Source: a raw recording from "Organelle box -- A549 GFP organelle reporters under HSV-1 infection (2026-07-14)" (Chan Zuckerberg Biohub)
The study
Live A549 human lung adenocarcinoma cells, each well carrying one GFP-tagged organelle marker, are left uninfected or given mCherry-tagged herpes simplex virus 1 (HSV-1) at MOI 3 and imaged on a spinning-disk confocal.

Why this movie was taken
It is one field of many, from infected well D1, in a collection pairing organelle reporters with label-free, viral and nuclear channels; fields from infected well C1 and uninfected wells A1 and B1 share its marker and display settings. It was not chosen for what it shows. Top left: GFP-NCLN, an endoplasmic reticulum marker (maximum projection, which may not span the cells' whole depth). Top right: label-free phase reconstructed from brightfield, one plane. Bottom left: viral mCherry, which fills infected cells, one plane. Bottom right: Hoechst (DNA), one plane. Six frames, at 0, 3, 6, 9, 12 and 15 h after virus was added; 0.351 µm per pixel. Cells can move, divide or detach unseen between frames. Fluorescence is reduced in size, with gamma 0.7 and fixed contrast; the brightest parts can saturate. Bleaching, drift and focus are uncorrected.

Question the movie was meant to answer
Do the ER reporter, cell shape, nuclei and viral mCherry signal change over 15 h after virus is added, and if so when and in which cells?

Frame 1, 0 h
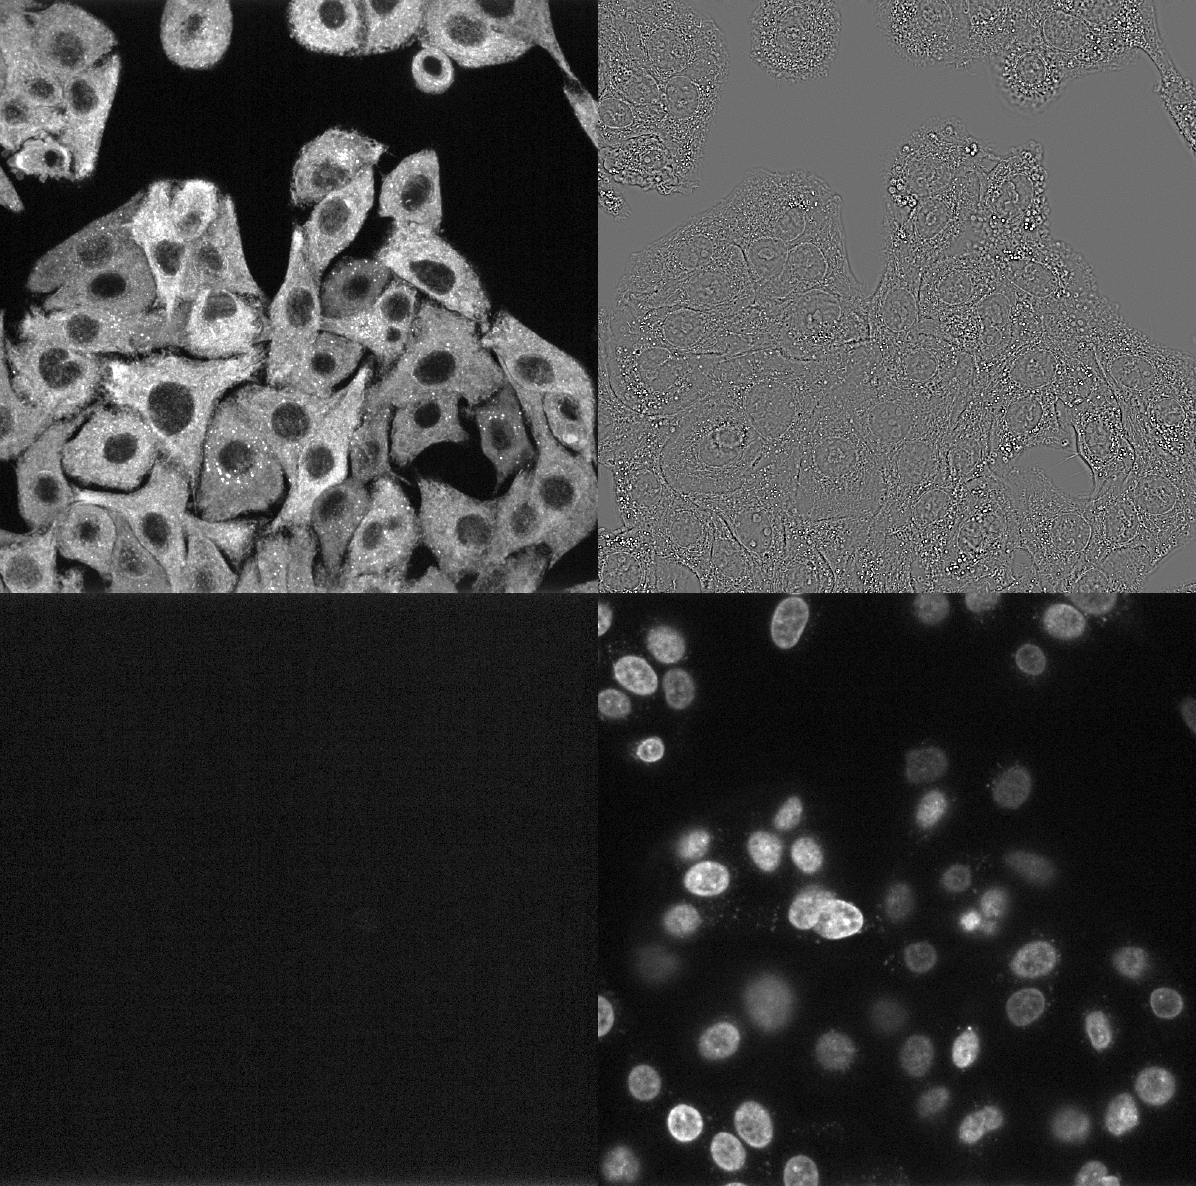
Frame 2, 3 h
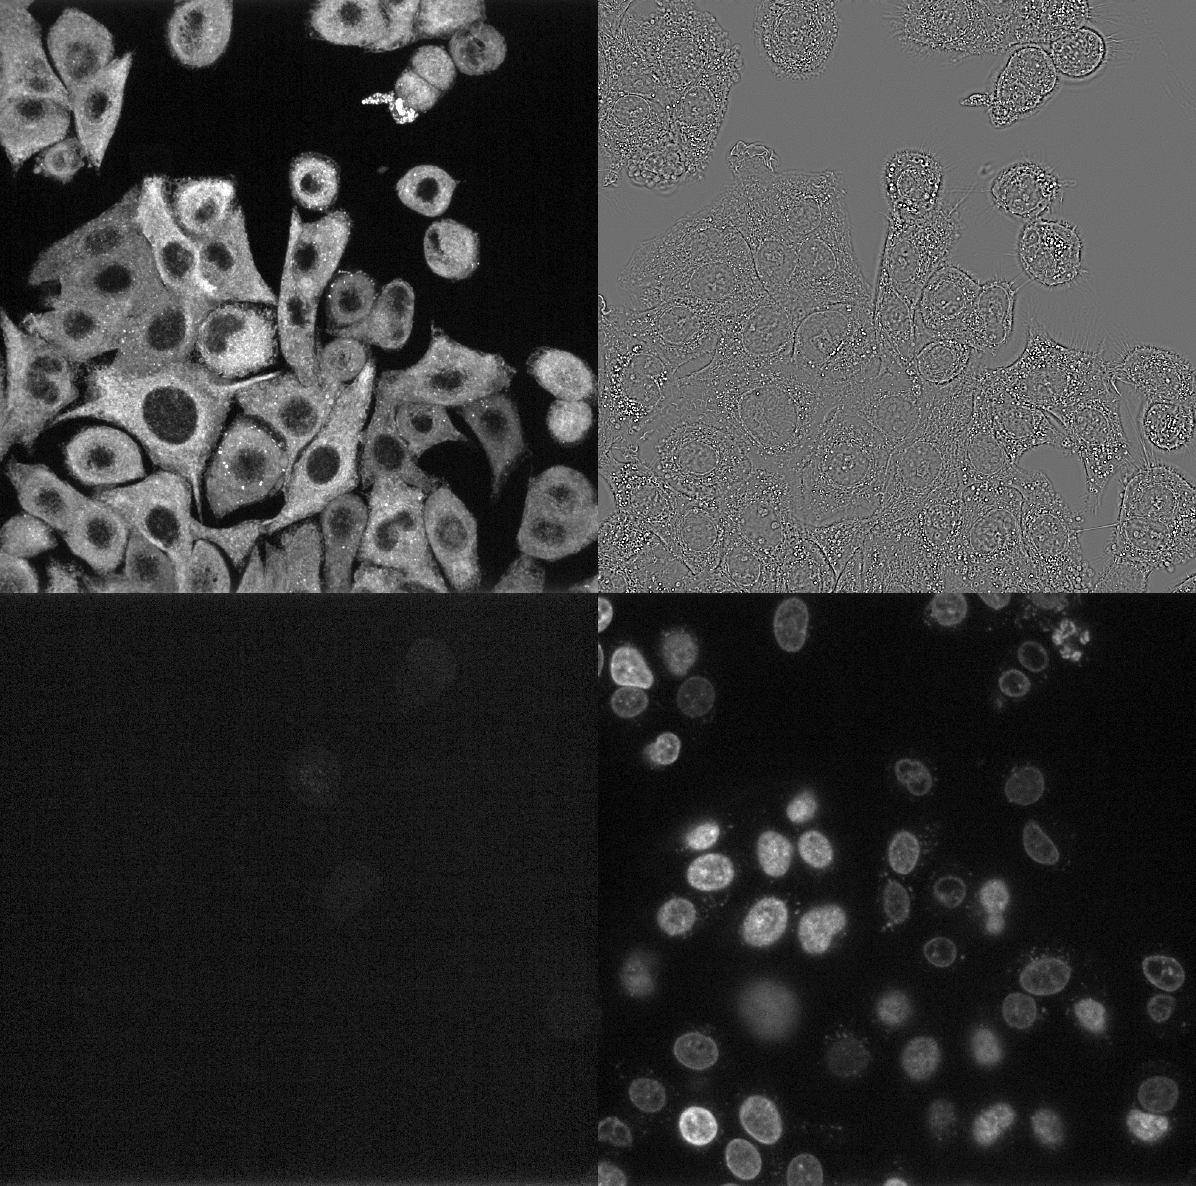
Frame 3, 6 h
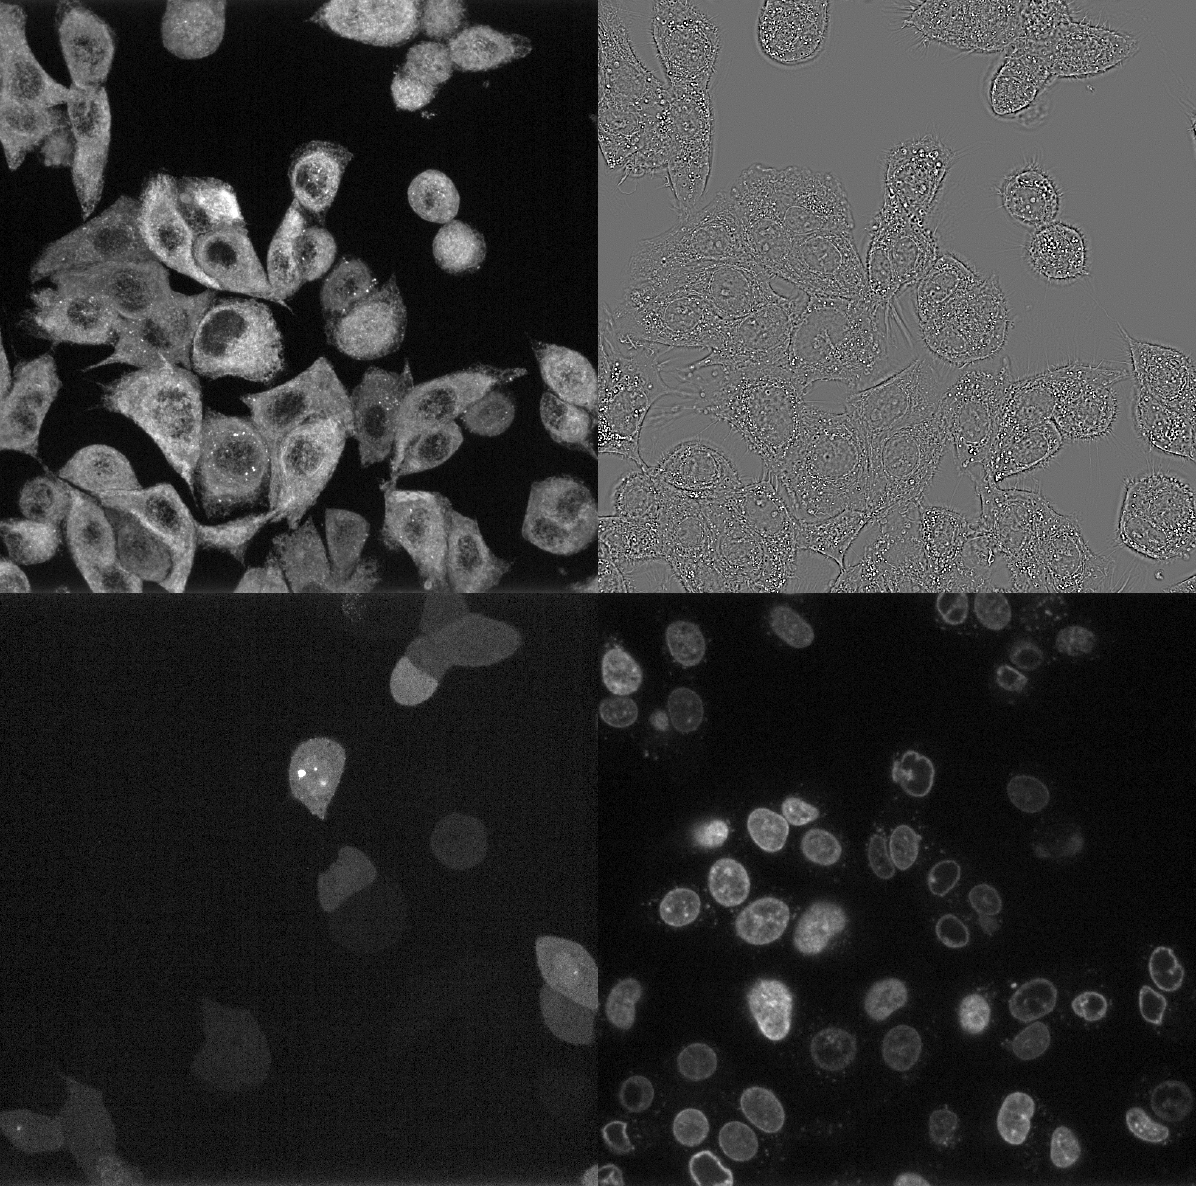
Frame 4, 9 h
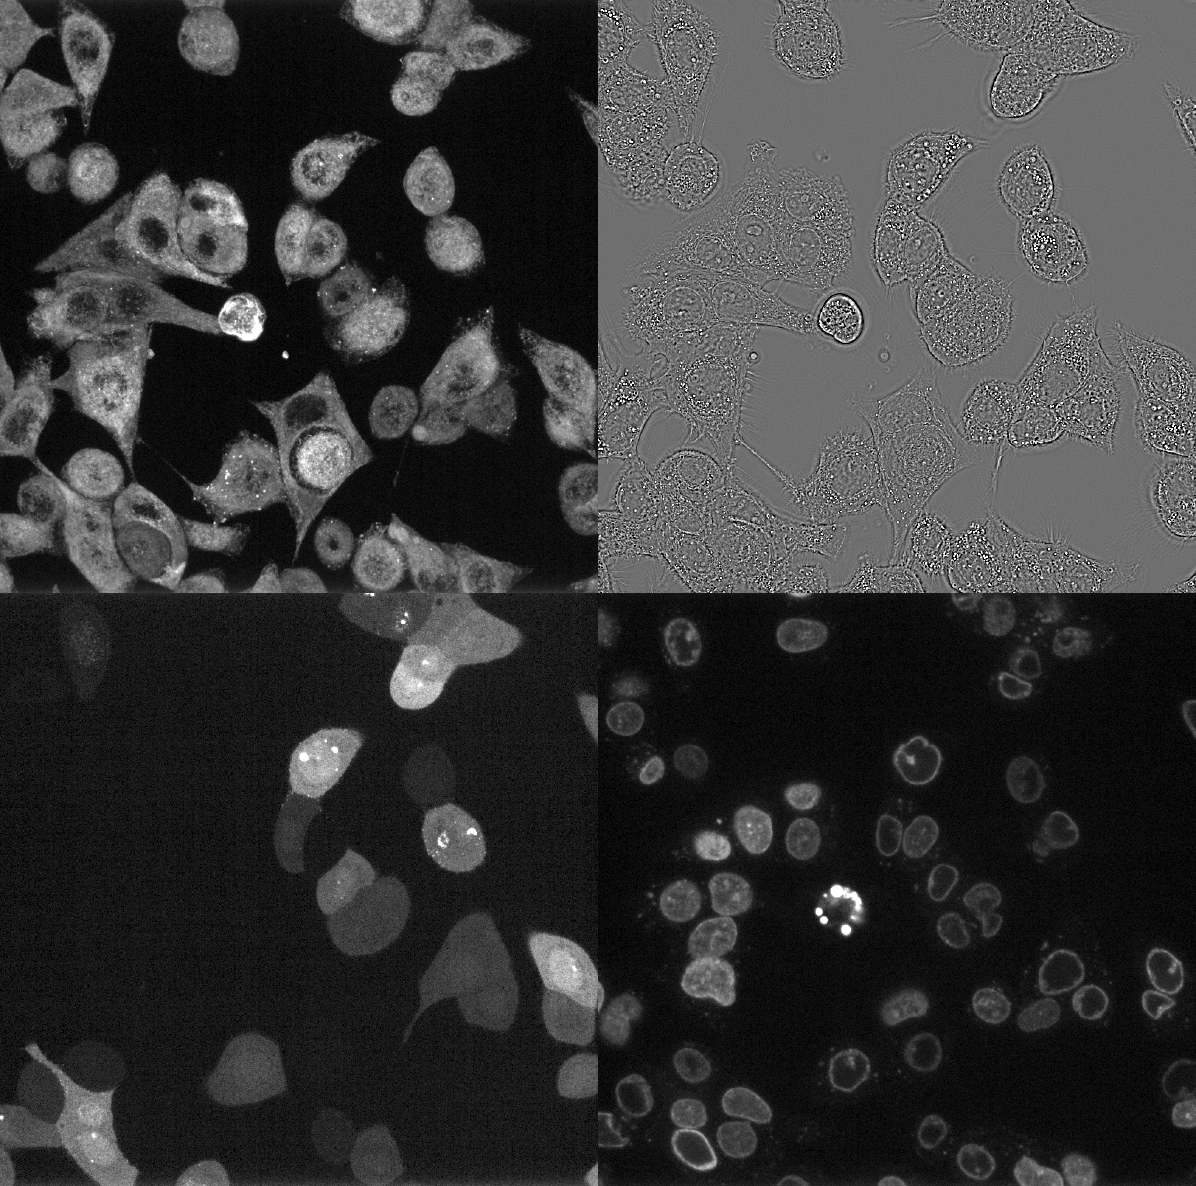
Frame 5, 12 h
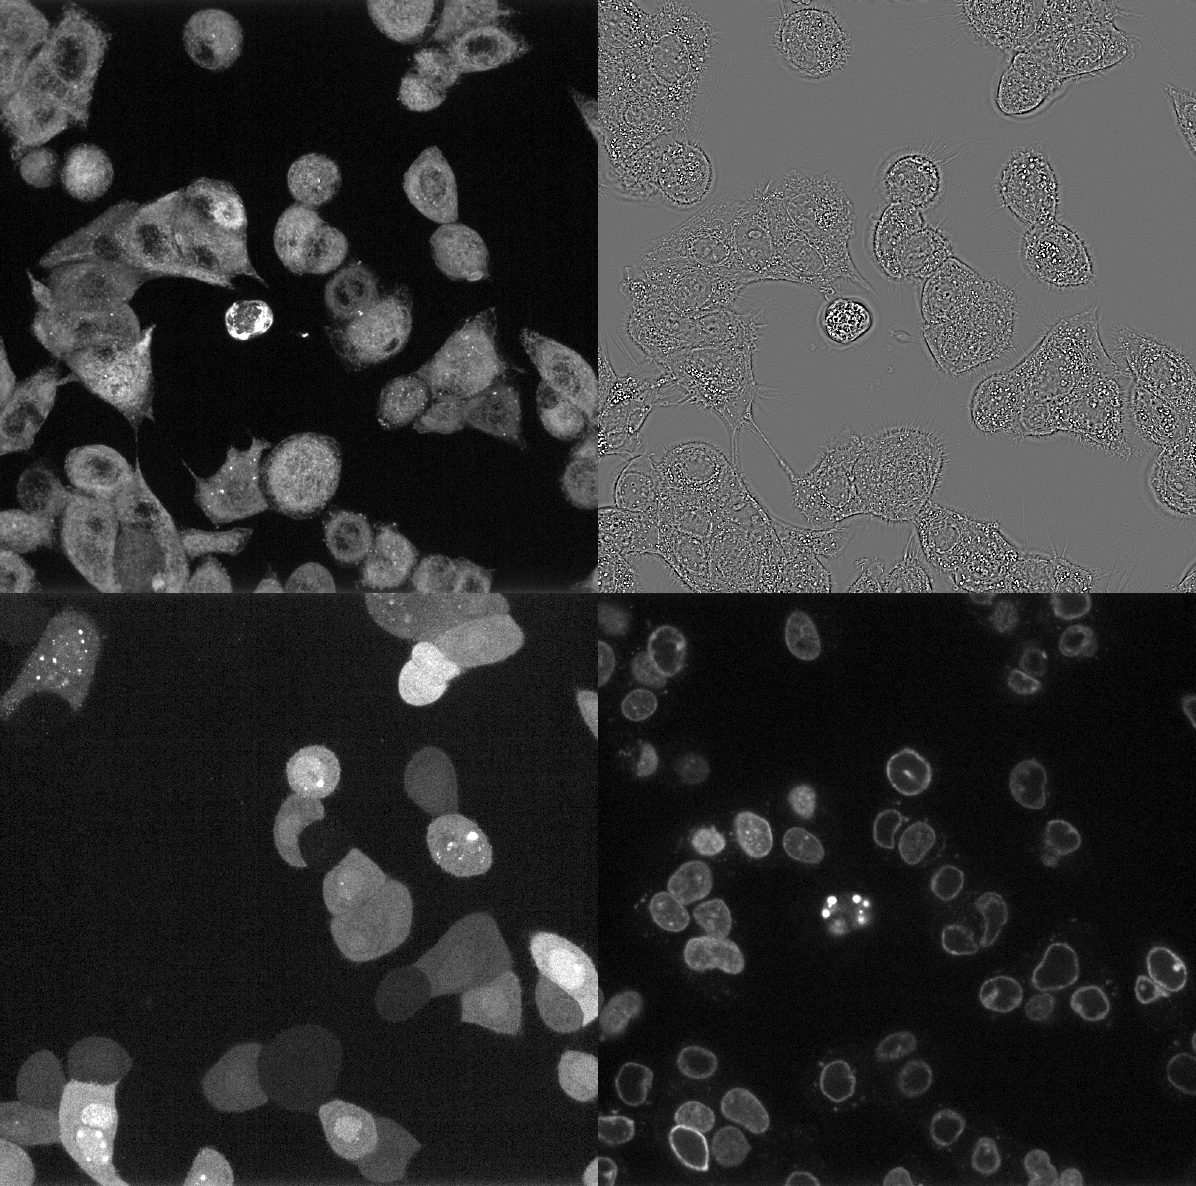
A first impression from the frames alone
A contiguous island stays mCherry-negative for 15 h although it already has a free edge at 0 h. Frames: this group keeps textured nuclei and no visible mCherry to 15 h, while detached or edge cells elsewhere turn positive from 3 h. Its upper margin borders empty substrate from the first frame, so lack of a free edge cannot by itself explain the sparing. The island still narrows and its nuclei crowd together, so it is not behaving as a fully undisturbed group. Known: independent infection at an effective MOI of 3 would leave about 5% of cells uninfected. Inference: shared resistance, receptors hidden in junctions, clonal differences, very slow infection, or a lower effective dose there. Spatial clustering is the unexplained part.

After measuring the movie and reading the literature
Herpes infection skips a patch of neighbouring cells
In a dish of lung cancer cells given herpes virus, a patch of eight neighbouring cells shows no viral signal at 15 hours; such patches exceeded chance in both fields checked from that well, but not robustly in two fields from a second well.

What cannot be tested here comes first: no immediate-early viral protein, receptor, junction, interferon or lineage marker exists, so the cause of the sparing is unknown, and mCherry-negative does not mean uninfected.

The island is real. 8 of 8 nuclei at left centre, and their surrounding rings, show no viral mCherry at 15 h, where a faint positive reads about 10 units and the median nucleus over 100. The panel is blank over them in every frame.

In this field the contiguity exceeds chance: 65% of a negative cell's neighbours are negative against 27% expected. This survives four cut-offs, skipping the nearest neighbour and removing a linear gradient. The island carries it; without it the rest is random. D1_1, from the same well and not chosen for the effect, passes the same tests. The other well does not: C1_3 shows no clustering, and C1_8's graded pattern disappears with a linear gradient. So the robust result is 2 of 2 fields in one well and 0 of 2 in another. The uninfected movies show no virus-like signal.

Persistence also differs. In C1_3 negatives fall from 18 of 60 to 5 of 56 between 15 and 18 h; in C1_8 they stay at 14. The main film ends at 15 h.

The 5% benchmark is the wrong null: 27-39% of nuclei are negative in all four fields. Published work found only half of fibroblasts expressing ICP4 at MOI 2 (PMC6570482).

The reader was right that lacking a free edge does not explain this island: 43 px from an edge at 0 h against 41 px for positives, though with only five tracked nuclei. Across fields, depth has a weak 0 h effect (rho -0.21, p 0.04), in line with the known density effect (PMC5676043).

Nuclei brighter in Hoechst at 0 h have less mCherry at 12 h (rho -0.35, 113 cells), in three of four fields. Stain dose, cell state and focus are not separated.

The island retracts while uninfected cultures spread, and 3 of 8 nuclei look rim-like, so early infection is possible.

Could the data format produce it? GFP projection does not enter the mCherry measure. mCherry and Hoechst are single planes; the nuclei are in the Hoechst plane, and I assume mCherry shares it. Vignetting was removed using the 0 h frame. Gamma was inverted; saturation affects only bright cells. Three-hour sampling could hide brief signal or exchange of cells.

Conclusion: a confirmed patch of late, failed or not yet visible infection, a local case of known HSV-1 heterogeneity.

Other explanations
1. Local differences in virus delivery, about 20%. For: in C1_8 a linear gradient accounts for the graded pattern; clustering is well-specific. Against: D1 patches survive gradient removal, and positives border the island. Finer unevenness is not excluded.
2. Hoechst-linked sparing, about 20% as a contributor. Seen: nuclei brighter at 0 h have less mCherry at 12 h (pooled rho -0.35, p 0.0003, n 113); significant in 3 of 4 fields, absent in C1_3 (-0.04, p 0.82). Island 321 v 184 for positives (5 v 19 cells). Adding it to edge distance lowers residual correlation in main (0.39 to 0.19) and D1_1 (0.61 to 0.26) but not C1_8 (0.34 to 0.43) or C1_3 (0.29 to 0.29). Could be dye dose, chromatin or cell cycle, cell height or focus. Found post hoc, one plane, uncorrected for several traits tried.
3. Receptor hidden in junctions, about 15%. For: weak edge effect. Against: island edge distance; no stain.
4. Clonal resemblance, about 20%. Fits contiguity; skipping the nearest neighbour removes simple sister pairs, not larger clones. No lineage before 0 h.
5. Interferon or other paracrine protection, about 10%. No reporter.
6. Chance, <2% for this field alone, though it was chosen after being seen; D1_1 was not, but shares the well.
7. Focus, vignetting or display artefact, <3% (see full report).
These overlap and need not sum to one.

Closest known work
Nearest: PMC5676043 (opened at passages): live single-cell imaging of HSV-1 expressing CFP. Same: local cell density lowers the chance of viral gene expression (0.6 with fewest neighbours, 0.4 with most), as do late cell-cycle position and low motility. Differs: MOI 0.5, other cell lines; no contiguous spared patches in the passages read. Left as new: a patch of touching negative cells in A549 at nominal MOI 3, not explained by edge distance, in one well. My own neighbour count gave only rho -0.15, p 0.12.
PMC6570482 (opened): at MOI 2 only about 50% of fibroblasts became ICP4-positive though nearly all should have met viral genomes. Accounts for large negative fractions; no patches in the passages read.
PMC10374626 (opened): fixed HeLa; cell state predicts HSV-1 infection, and uninfected neighbours of infected cells change state.
PMC10308952 (opened): stratified keratinocytes; areas forming tight junctions are spared and nectin-1 is hidden.
PMC3931628, PMC6537617 (abstracts in search only): opening junctions frees nectin-1.
PMC10986486, PMC5571260, PMC12716813 (abstracts in search only): Hoechst-type dyes inhibit poxviruses, bisbenzimides inhibit human cytomegalovirus. Neither HSV-1 nor uneven imaging stain was seen there.

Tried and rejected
Against a general claim: clustering in C1_3 (p 0.15, four cut-offs p 0.09-0.22) and graded correlation in C1_8 after gradient removal (p 0.30); C1_3 largest cluster 3, expected 4.2. At 18 h clustering of negatives is weak in C1_8 (39% v 25%, p 0.03) and absent in C1_3 (p 0.18).
No significant relation with 12 h mCherry: neighbours within 80 px (p 0.12), nuclear area (p 0.20), edge sharpness (p 0.11), GFP (p 0.31) and Hoechst texture (p 0.46) at 0 h. Integrated Hoechst is weaker than mean (-0.22, p 0.02). Controlling for sharpness leaves Hoechst at -0.48, -0.63, -0.33 and +0.10.
Edge distance at 3 h of cells negative at 12 h: deeper in 3 of 4 fields, not C1_8 (p 0.38).
Rim/core Hoechst as an early infection mark: 1.00 before conversion v 0.84 for staying negative (78 v 247 cell-intervals, pooled, not independent), too overlapping to call single cells.
Tracking keeps roughly half the cells and favours those that move little; only 5 of 8 island cells were tracked to 12 h.

